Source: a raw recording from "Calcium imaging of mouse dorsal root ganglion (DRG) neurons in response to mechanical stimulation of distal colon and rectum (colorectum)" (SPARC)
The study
The authors keep mouse dorsal root ganglia (DRG) connected to the colorectum ex vivo, in warm Krebs solution, and image how sensory neurons respond to mechanical stimuli (distension, mucosal shear) and to chemicals (acidic hypertonic solution, inflammatory soup), and where responding neurons lie.

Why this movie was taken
It is one of many recordings made to survey ganglia across spinal levels, animals and stimuli; it was not chosen for what it shows. It films the S1 DRG of a male mouse, 14.5 weeks, saline group. VGLUT2 neurons express GCaMP6f (brighter when calcium rises). The stimulus, inferred from the file name, is probably graded colorectal distension (15 to 60 mmHg); onset times are not recorded. 'lyr1' probably means a focal layer. Top: widefield fluorescence, reduced in size. Bottom: same field, aligned, showing each spot's rise over baseline relative to its surroundings (black none, white 7%), lightly smoothed; it hides field-wide changes, and focus shifts, movement, debris or dust can light it up. 172 frames, 0 to 39.9 s (about 0.23 s apart), one in 14 of 2400, so brief events can be missed. The listed frame rate and pixel size do not fit this file; scale unknown. Only a small share of the neurons serve the colon.

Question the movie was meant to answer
Does calcium change in any neurons of this ganglion during the recording, and if so where and when?

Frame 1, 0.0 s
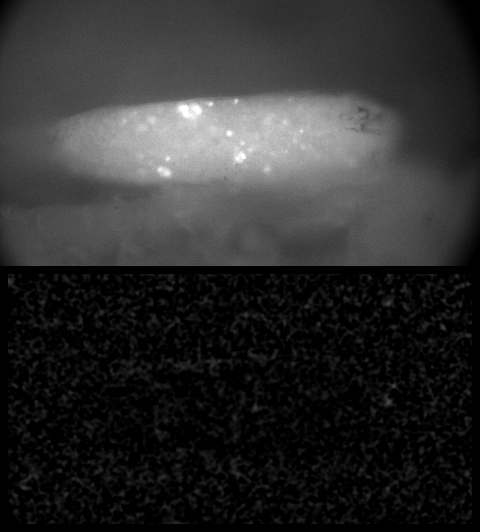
This S1 dorsal root ganglion packs together the cell bodies of sensory neurons, each with a single axon that splits, one branch running to the periphery and the other to the spinal cord. The few that serve the colorectum reach it mainly through the pelvic nerve. From other work, stretching the gut wall opens mechanically gated channels in their endings, and the resulting spikes travel toward the cord and invade the soma. There, voltage-gated calcium channels open and GCaMP6f brightens, so a soma flash reports spikes that probably began far away in the colon. The experiment probably uses graded distension to find which neurons respond and at what pressure.

At this moment the ganglion appears quiet: the rise-over-baseline map holds only faint, noise-like texture both inside and outside the ganglion, with no soma-sized spot standing out. Several somata, some clustered along the margins, are nevertheless bright in the fluorescence view. That brightness could reflect strong GCaMP expression, high resting calcium or injured, calcium-loaded cells, and one frame cannot separate these; it is not evidence of firing. Most neurons merge into a diffuse glow, partly because widefield light mixes in out-of-focus cells, so weak responses from deeper neurons could be hard to see.

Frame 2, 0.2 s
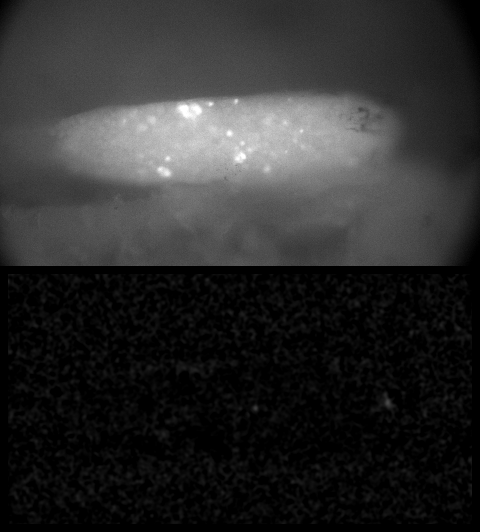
The ganglion is still essentially quiet: no neuron shows a clear calcium rise, and the bright somata keep the same positions and brightness, which fits high expression or resting calcium more than ongoing firing.

Two weak spots do now stand out in the rise map, one small and compact near the middle of the ganglion, the other more irregular at the end that carries dark debris. Both were already hinted at in the first frame, so my statement that nothing stood out was slightly too strong. They are clearer now mainly because the background noise has dropped, so they do not mark a new onset.

The compact spot could be one soma whose calcium is slightly above baseline, perhaps from low spontaneous firing. The other lies by the ganglion's edge and the debris, where a small movement could produce it. An interval of 0.2 s cannot settle either, and nothing here ties them to a colonic stimulus.

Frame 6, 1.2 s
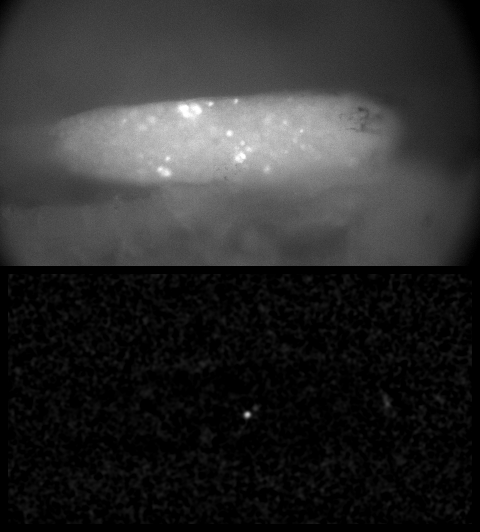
One neuron near the middle of the ganglion is now taking up calcium. It first shows faintly at about 0.5 s, just beside the weak compact spot I noted earlier, and climbs in every sample to become clearly the strongest signal at 1.2 s, when its soma is about 8% brighter than at rest. In the fluorescence view a small soma at about this place, next to a bright cluster, has also become easier to see.

A single spike usually lifts GCaMP6f within a few tens to a hundred or so milliseconds, so a climb lasting about 0.7 s fits a spike train better, with each spike adding calcium faster than the soma clears it. Movement or refocusing is less likely, because the other bright somata do not light up with it.

The whole preparation gives one very small jolt at 0.5 s, just as this rise begins. A mechanical stimulus starting at the colon could tug the tissue in this way, so the spikes may be the response to a first distension step, but a single jolt may be coincidence and spontaneous firing remains open.

The earlier compact spot stays weak, and the patch at the debris end fades slightly, so neither joins this rise.

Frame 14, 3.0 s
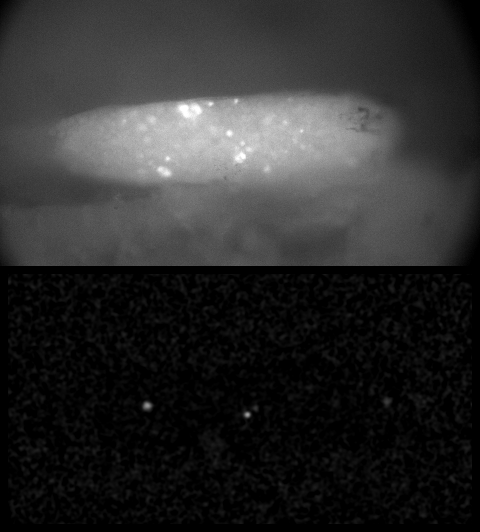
A second neuron is now raising its calcium while the first recovers. The first soma peaked at about 1.4 to 1.9 s and has dimmed since, so its spikes have probably slowed or stopped and pumps and mitochondria are clearing calcium faster than it enters. This rise and gradual fall in one fixed, soma-sized spot strengthens the case for firing.

The new responder lies further from the debris end. It is absent at 2.3 s, clear at 2.8 s and brighter at 3.0 s, and a faint soma is now visible there in the fluorescence view. Its broader spot could mean a larger cell body or one slightly out of focus. The two neurons start about 2 s apart with no new jolt of the tissue between them, which could reflect different thresholds or speeds of response to one stimulus, or unrelated spontaneous firing.

The debris-end patch has become rounder, possibly a cell, but movement remains plausible. A diffuse haze also builds near the lower margin. The dark specks beside it keep their places, so drifting debris does not explain it, and light from active neurons below the focal plane is possible.

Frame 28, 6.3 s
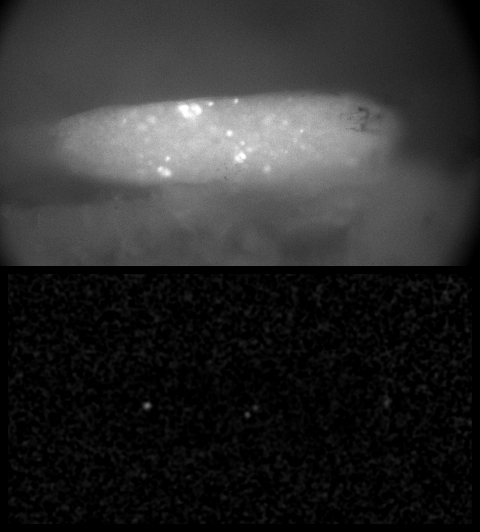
Both responding neurons keep firing for a while and then quieten, with different time courses. The first soma dims by 3.5 s, brightens again from about 3.7 to 4.9 s, then fades until it barely exceeds its weak neighbour. That second rise probably reflects another spike burst, so the earlier decline was a pause rather than the end of its activity. The second neuron instead holds high calcium from about 3.5 to 5.6 s and is only partly recovered at 6.3 s. GCaMP6f usually falls within about a second once spiking stops, so this plateau suggests sustained firing, though slow calcium clearance could prolong it.

The preparation shifts slightly again from 4.7 s and springs back by about 5.5 s, roughly 5 s after the first jolt, and both neurons decline from then on. In earlier work with this preparation each distension step lasted 5 s (PMC6513768), so a first step ending here is a reasonable guess; both endings adapting, or two cells coinciding by chance, would look similar.

The weak compact spot is unchanged. The lower-margin haze fades along with the neurons, which fits out-of-focus neuronal activity, and the debris-end patch is irregular and flickering again, which weakens my suggestion that it was a cell.

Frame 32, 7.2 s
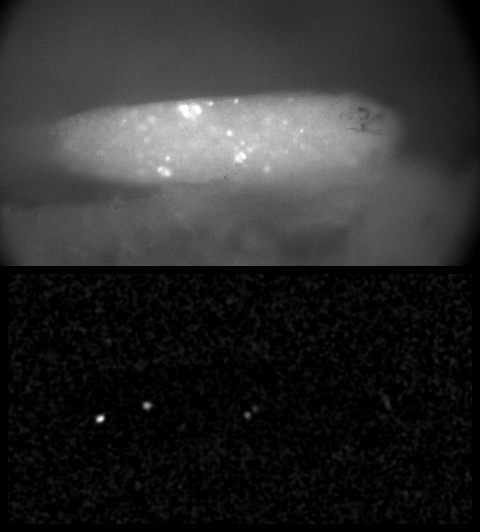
A third neuron has begun to fire, near the end of the ganglion opposite the debris and beyond the second responder. Its soma shows no rise at 6.8 s, a faint one at 7.0 s and the strongest signal in the ganglion at 7.2 s, already about 11% above rest, when a small cell body also emerges there in the fluorescence view. Calcium climbs faster than in the first neuron, which fits a dense spike burst, though a dim resting soma also makes the relative rise look large.

The other two neurons rise again at about the same time. The second stops recovering and brightens modestly from 7.0 s, while the first, almost at baseline at 6.8 to 7.0 s, is visible again at 7.2 s. The weak compact neighbour and the bright somata do not follow, so a focus shift is unlikely.

All three start within about half a second of a second jolt of the whole preparation, at 6.8 s and about 6.3 s after the first. This favours a shared mechanical drive, probably the next distension step. A neuron that stays silent on the first step and fires on the second would fit a higher threshold: in earlier work steps rose through 15, 30, 45 and 60 mmHg, and high-threshold muscular afferents answered only from 30 mmHg (PMC6513768). The pressure here is not recorded, so that assignment is a guess.

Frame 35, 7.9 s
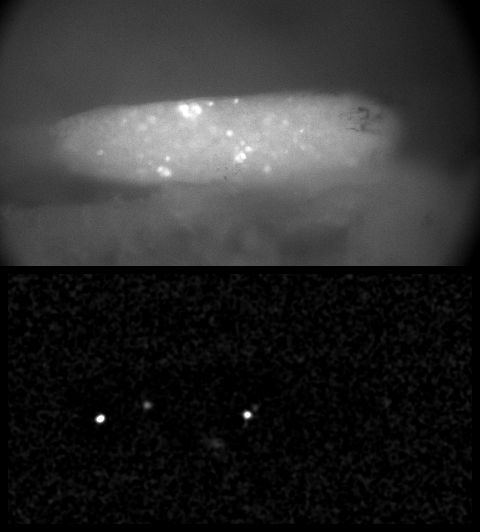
Two neurons are now firing strongly together while the second one continues to recover. The third neuron's calcium climbs further and reaches the ceiling of the rise map by about 7.5 s; in the fluorescence view it goes on to about 19% above rest at 7.9 s, so spikes are still arriving. The first neuron grows in every sample from 7.2 s to 13 to 14% above rest, and both somata now stand out in the fluorescence view. This is the first neuron's third rise, after those near 0.5 and 3.7 s, so it appears to fire in repeated bursts.

The second neuron fades steadily after its small upturn, so any drive shared since the jolt at 6.8 s does not act equally on all three. Its ending could have adapted after the previous episode, or lie where the wall is stretched less; independent firing remains possible.

The diffuse haze returns near the lower margin from 7.5 s, together with the first and third neurons and without any movement of the specks beside it. Light scattered up from active, out-of-focus neurons now explains it better than debris does.

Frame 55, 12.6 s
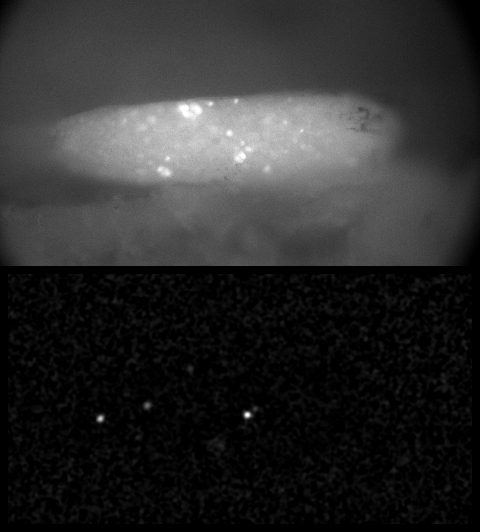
The first and third neurons keep firing for several seconds before the third begins to recover. The third soma declines slowly from about 19% above rest at 7.9 s to 14% at 11.9 s, then nearly halves between 12.1 and 12.6 s. The slow part fits a spike rate that adapts while the stimulus lasts; the quick part fits spikes dropping away, so that pumps remove calcium with little new entry. Its fall begins a little over 5 s after the jolt at 6.8 s, about when a 5 s distension step would end, though no return movement marks that end. The first neuron sags from about 14% to 11% over the same period and remains strongly raised, its longest episode so far.

The second neuron brightens modestly by 9.6 s and briefly again at 11.0 s, then fades by 11.9 s, probably reflecting a few more spikes. Three neurons active together fit a sustained stimulus with different adaptation rates, and the mismatched details suggest that each ending follows it in its own way.

A faint spot emerges at the bright cluster on the upper margin by 12.6 s; slight movement of those bright cells could produce it. The lower-margin haze persists while the neurons are active.

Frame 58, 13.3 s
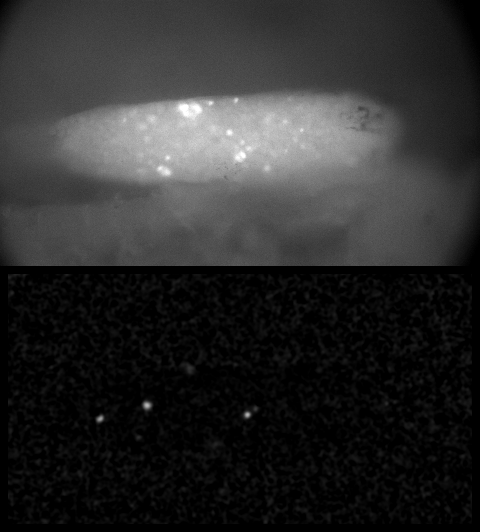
The second neuron has started another firing episode while the other two recover. Its soma is only modestly raised at 12.6 to 12.8 s, then climbs through 13.1 s to become the strongest signal at 13.3 s; so quick a rise fits a renewed spike burst adding calcium faster than the cell can clear it. Over the same 0.7 s the first neuron fades steadily from its long episode and the third dims more slowly, so their spike rates have probably dropped.

Between 13.1 and 13.3 s the whole preparation shifts abruptly, still by less than a tenth of a soma's width but more than before, and about 6.5 s after the previous jolt. So regular a repeat makes a series of distension steps the best explanation, with the second neuron the first to answer this one while the other two are still clearing calcium from the last. Opposite changes in separate somata argue against the shift itself, or a focus change, producing the signals.

A faint, soma-sized spot near the lower margin, beyond the second neuron, is slightly clearer and could be a weak fourth responder. The signal at the upper cluster is broader but lies along its edge, so movement still fits. The lower-margin haze weakens a little, in step with the two recovering neurons.

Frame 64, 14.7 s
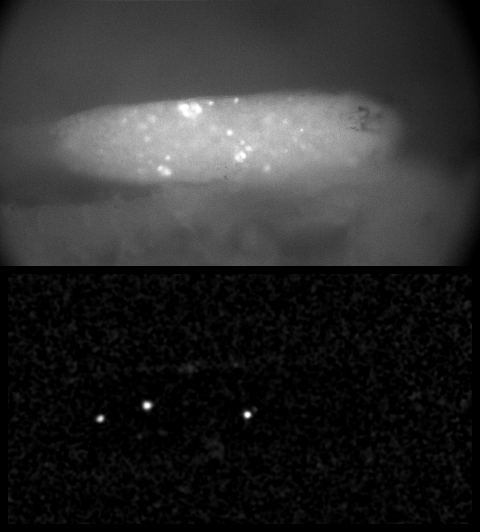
All three neurons are now firing at once, after starting one after another. The second soma climbs on to near the map's ceiling by about 13.8 s and holds there. The third reverses its decline at 13.5 s and peaks at about 13.8 to 14.0 s, and the first rises from 13.8 s to the ceiling by 14.2 s. Renewed spike bursts before full recovery fit these reversals: the interval since the last episode was too short for the somata to clear their calcium.

The third soma then loses a clear part of its signal by 14.5 s and rises slightly at 14.7 s. Because it can clear calcium this quickly, its earlier plateau of over 4 s more likely reflected continued spiking than slow clearance.

All three onsets follow within about half a second of the tissue shift at 13.1 to 13.3 s, and the ganglion stays in its displaced position, as it might while a distension step pulls on the nerve. A shared mechanical drive is now more plausible than independent bursting, with each ending adding its own delay and pattern.

The possible fourth responder near the lower margin stays faint. The upper-cluster signal now stretches along the ganglion's edge, which the displacement readily explains.

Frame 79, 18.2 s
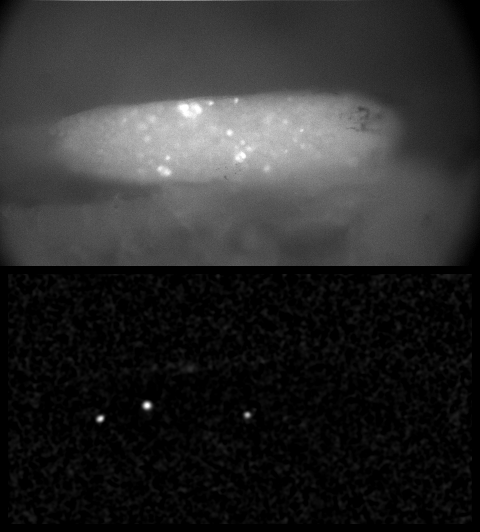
All three neurons keep their calcium high together for about 3 s, and then the first begins to recover. The third soma regains its strong signal by 15.4 s and the second stays at or near the map's ceiling, so both are probably still receiving spikes. The first holds high until about 16.5 s, weakens by 17.0 to 17.7 s and is clearly dimmer at 18.2 s, so its spike rate has probably dropped. The ganglion stays displaced throughout, so a maintained stretch of the colon probably sustains this overlap and the first neuron's decline reflects its own adaptation.

Two weak cells probably join. One lies between the second and first neurons: it rises from about 14.9 s, peaks at only about 2% at 16.6 to 16.8 s and is nearly gone by 18.2 s. The other lies inside the ganglion between the first neuron and the debris end; it strengthens from 15.4 to 16.3 s, is almost absent at 17.0 s, returns at 17.7 s and fades by 18.2 s. Both are soma-sized and rise and fall while the tissue is held still, so movement is an unlikely cause, but such small signals remain tentative. The possible responder near the lower margin has faded, leaving little support for it.

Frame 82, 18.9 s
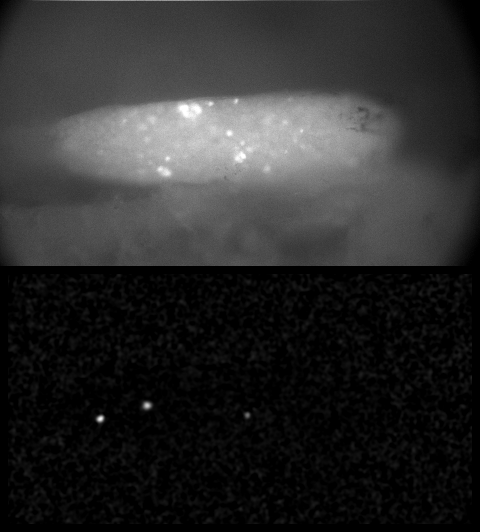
The second neuron now joins the first in recovering, while the third keeps firing. The second soma is still near the map's ceiling at 18.2 s, then dims through 18.7 and 18.9 s, so its spikes have probably slowed after more than 4 s of sustained activity and calcium clearance now outpaces entry. The first soma continues to fade but has not reached baseline. The third holds its signal and is slightly brighter at 18.9 s, which suggests that spikes are still arriving, though the gain is small.

The ganglion springs back to its earlier position between 18.2 and 18.4 s, 5 s after it was displaced. That is the length of a distension step in earlier work (PMC6513768), so the pressure has probably just been released. The second neuron's decline starts with the release, as expected for an ending that follows stretch, while the first had already been fading and was probably adapting. The third keeps firing past the release, perhaps as an afterdischarge.

The stretched signal along the upper edge disappears by 18.7 s, once the ganglion is back in place, so displacement rather than firing produced it.

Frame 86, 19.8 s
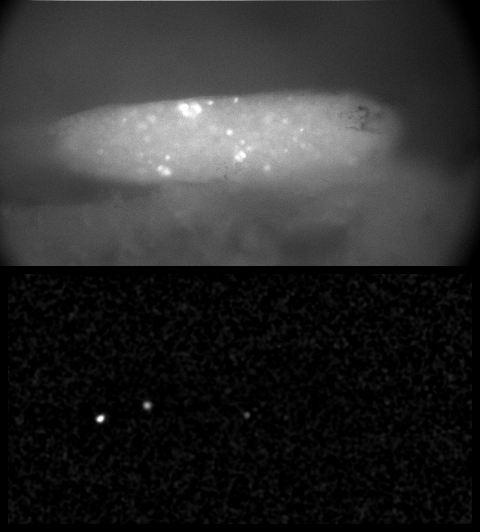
The third neuron is firing harder while the other two keep recovering. Its soma holds a steady level of about 10% above rest until 19.6 s, kept up by continuing spikes, then jumps to about 13% at 19.8 s, at or near the map's ceiling; the map's smoothing in time makes the climb look more gradual.

The second soma dims mainly up to about 19.4 s and then only slightly, still well above baseline. That slowing is gentler than GCaMP6f's usual decay, so a few spikes may still be arriving, or its large calcium load may be clearing slowly. The first neuron fades a little further.

The third neuron's jump coincides with another shift of the whole preparation at 19.8 s, the largest yet and again 6.5 s after the previous one. A new, stronger distension step probably begins here, and the third ending answers it first, whereas the second answered the last step first. An ending's order of response therefore depends on more than a fixed threshold, perhaps on how far each has recovered. The bright somata do not brighten with the shift, so it does not itself produce the signal. No new neuron clearly joins.

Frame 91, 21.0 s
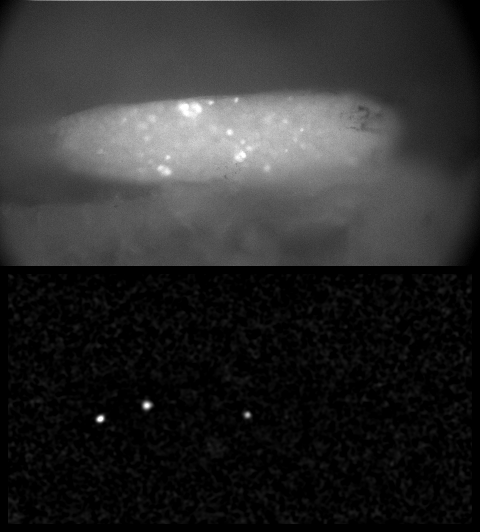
The second and first neurons resume firing almost together while the third stays strongly active, so all three are raised again. The second soma stops recovering and brightens by 20.3 s, climbing until about 20.5 to 20.8 s and then holding near the map's ceiling. The first turns upward by 20.3 s and reaches a moderate level by 20.5 to 20.8 s, still the weakest of the three. Spikes are probably adding calcium faster than either soma clears it, on top of what remained from the previous episode. The third stays at or near the ceiling, at 12 to 13% above rest, below the 19% it reached on its first episode even though the tissue is pulled further, which suggests that its ending has partly adapted or been inactivated.

The third began its jump about half a second earlier, with the tissue shift at 19.8 s, and the ganglion stays displaced. This repeats the recruitment near 14 s in a different order, so a shared stretch of the colon is the likeliest drive. Spontaneous contractions are a less likely one: in earlier work with this preparation the Krebs contained nifedipine (PMC6513768), which relaxes smooth muscle, although the solution used here is not specified to that detail.

The lower-margin haze returns with the neurons, still without a soma-like shape, as out-of-focus activity would.

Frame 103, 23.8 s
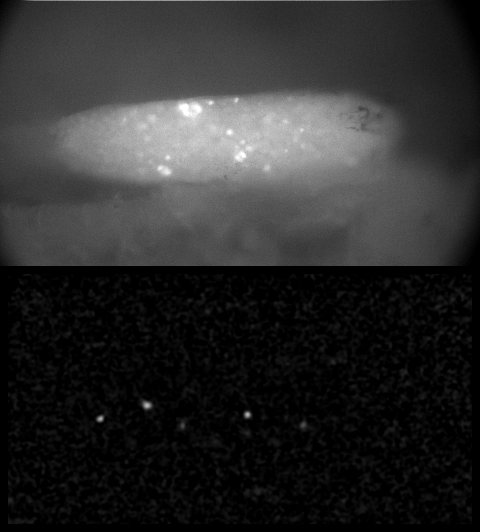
The three main neurons pass their shared peak and start to recover, while two weaker cells probably join. The first soma climbs to the map's ceiling by 21.5 to 21.7 s, holds until about 22.4 s, then dims, so its spikes have probably slowed. The third dips by 22.4 s, rebounds by 23.3 s and dims again, which fits a short extra burst. The second holds longest, weakening only from about 22.9 s. The ganglion stays displaced and nearly still throughout, so these declines probably reflect endings adapting to a maintained stretch rather than its release or movement.

Between the first neuron and the debris end, a faint spot appears by 21.5 s, strengthens to about 4% at 22.4 s, fades by 23.3 s and partly returns. It is my tentative cell from 15.4 to 17.7 s; another rise during a second displaced period makes weak firing convincing and favours shared drive.

Another faint spot, between the second and first neurons but nearer the second than the one at 16.8 s, emerges from about 22.6 s and reaches about 2%. The tissue is not moving then, and a neuron at this same place fires strongly in other recordings from this ganglion, so this is probably a real, weakly active fifth responder.

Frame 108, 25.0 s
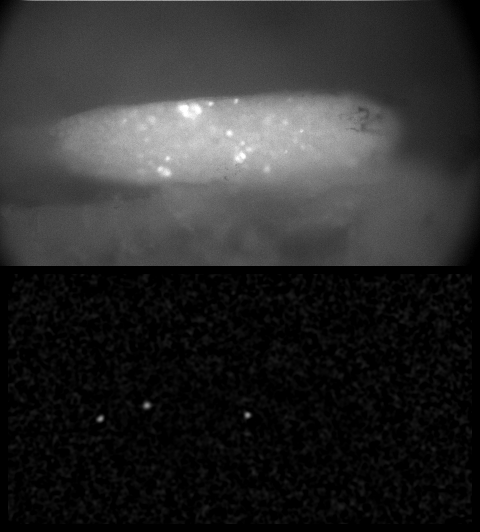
The first and third neurons fire one more short burst almost together, while the second keeps recovering. Both somata brighten by 24.3 s and peak near 24.5 s, then dim clearly by 25.0 s, so each probably received a few closely spaced spikes before clearance again outpaced calcium entry. The second soma fades through the whole interval, which argues against refocusing as the cause of the other two rises. The near-matched peaks fall in the last half second of the displaced period and could reflect a brief shared input, though chance overlap remains possible.

The ganglion springs back to its earlier position between 24.5 and 25.0 s, about 5 s after the shift at 19.8 s, so this stretch has probably just been released. All three neurons are still above baseline and falling, as expected once the pull on their endings stops.

The two weak cells return to background: the fourth by about 24.5 s, and the fifth, between the second and first neurons, by about 24.7 to 25.0 s. Both were fading before the tissue moved back, which again fits firing better than movement.

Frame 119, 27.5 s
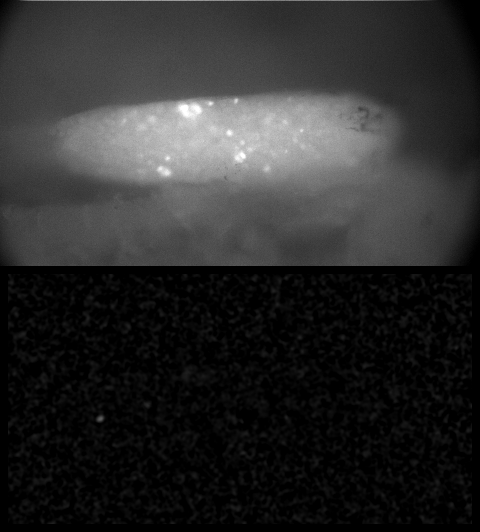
The shared active period ends: the first and second neurons return almost to baseline, while the third fires two more short bursts alone. The first soma loses most of its signal by 25.9 s and is no longer distinct by 27.1 s; the second fades more slowly and leaves only a trace. Both have probably nearly stopped spiking since the tissue sprang back at about 25 s, so pumps and mitochondria can clear the remaining calcium, with the slower fall reflecting a larger load or a few late spikes.

The third soma brightens briefly at 25.4 to 25.7 s, dims to a faint spot by 26.6 s, then brightens sharply again by 27.1 to 27.3 s, to about 6% above rest, and is weaker at 27.5 s, which fits two short spike trains. The other two show no matching rise and the ganglion makes no new shift, so these bursts are probably an afterdischarge in this one neuron, or spontaneous firing, rather than drive shared by all three.

The fourth cell flickers too weakly to count as firing again. A diffuse haze returns at the upper bright cluster, where slight movement remains the likelier cause.

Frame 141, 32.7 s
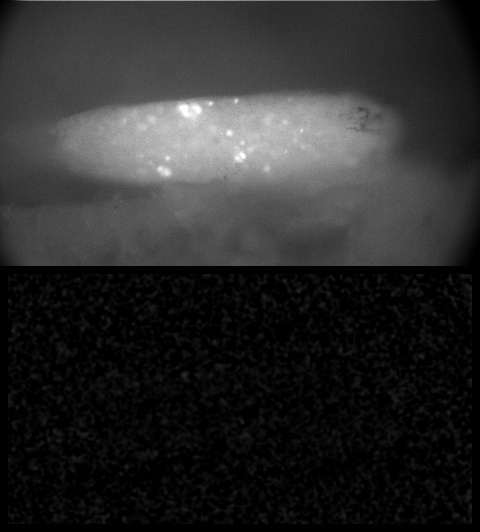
The ganglion has fallen silent. The third neuron's signal is gone by 28.5 s, and the second's last trace fades by 29.2 s. After that, no soma rises above the noise through 32.7 s, so all three main neurons have probably stopped firing or fire too sparsely to register. The third soma clears its small calcium load within about a second, as GCaMP6f's usual decay predicts, which again suggests that its long plateaus needed continued spikes.

This is the first sustained quiet since the opening moments: from about 0.5 to 27.5 s at least one of the three was nearly always raised. A joint silence of more than 3 s fits the loss of a shared drive, such as release of distension or relaxation of the gut wall, better than independent bursters pausing together. Without a pressure record, chance is not excluded.

The bright somata keep their brightness throughout, so it reflects expression or resting calcium rather than this activity.

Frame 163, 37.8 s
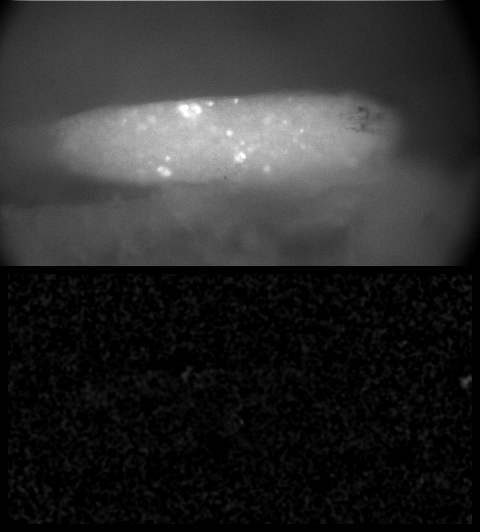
The ganglion stays silent: none of the three main neurons, nor the weaker cells, shows a calcium rise from 32.7 to 37.8 s. The joint quiet now exceeds 8 s, much longer than the pauses within the active period, so it is less likely that independent bursters simply paused together. The ganglion has also kept its resting position, with only slow drift and none of the abrupt shifts that came with earlier episodes, so the end of the mechanical stimulus fits better than endings adapting to a stretch that continues. Isolated spikes might still go undetected.

Faint signals do appear along the edge of the upper bright cluster and, by 37.8 s, as a thin arc beside the central bright cluster. They trace the borders of bright somata rather than filling a cell body, so slight tissue movement or a focus shift is the likelier source. The strongest change grows slowly over about 4 s at the border of the field, well outside the ganglion, where drifting material or movement explains it better than neuronal firing.

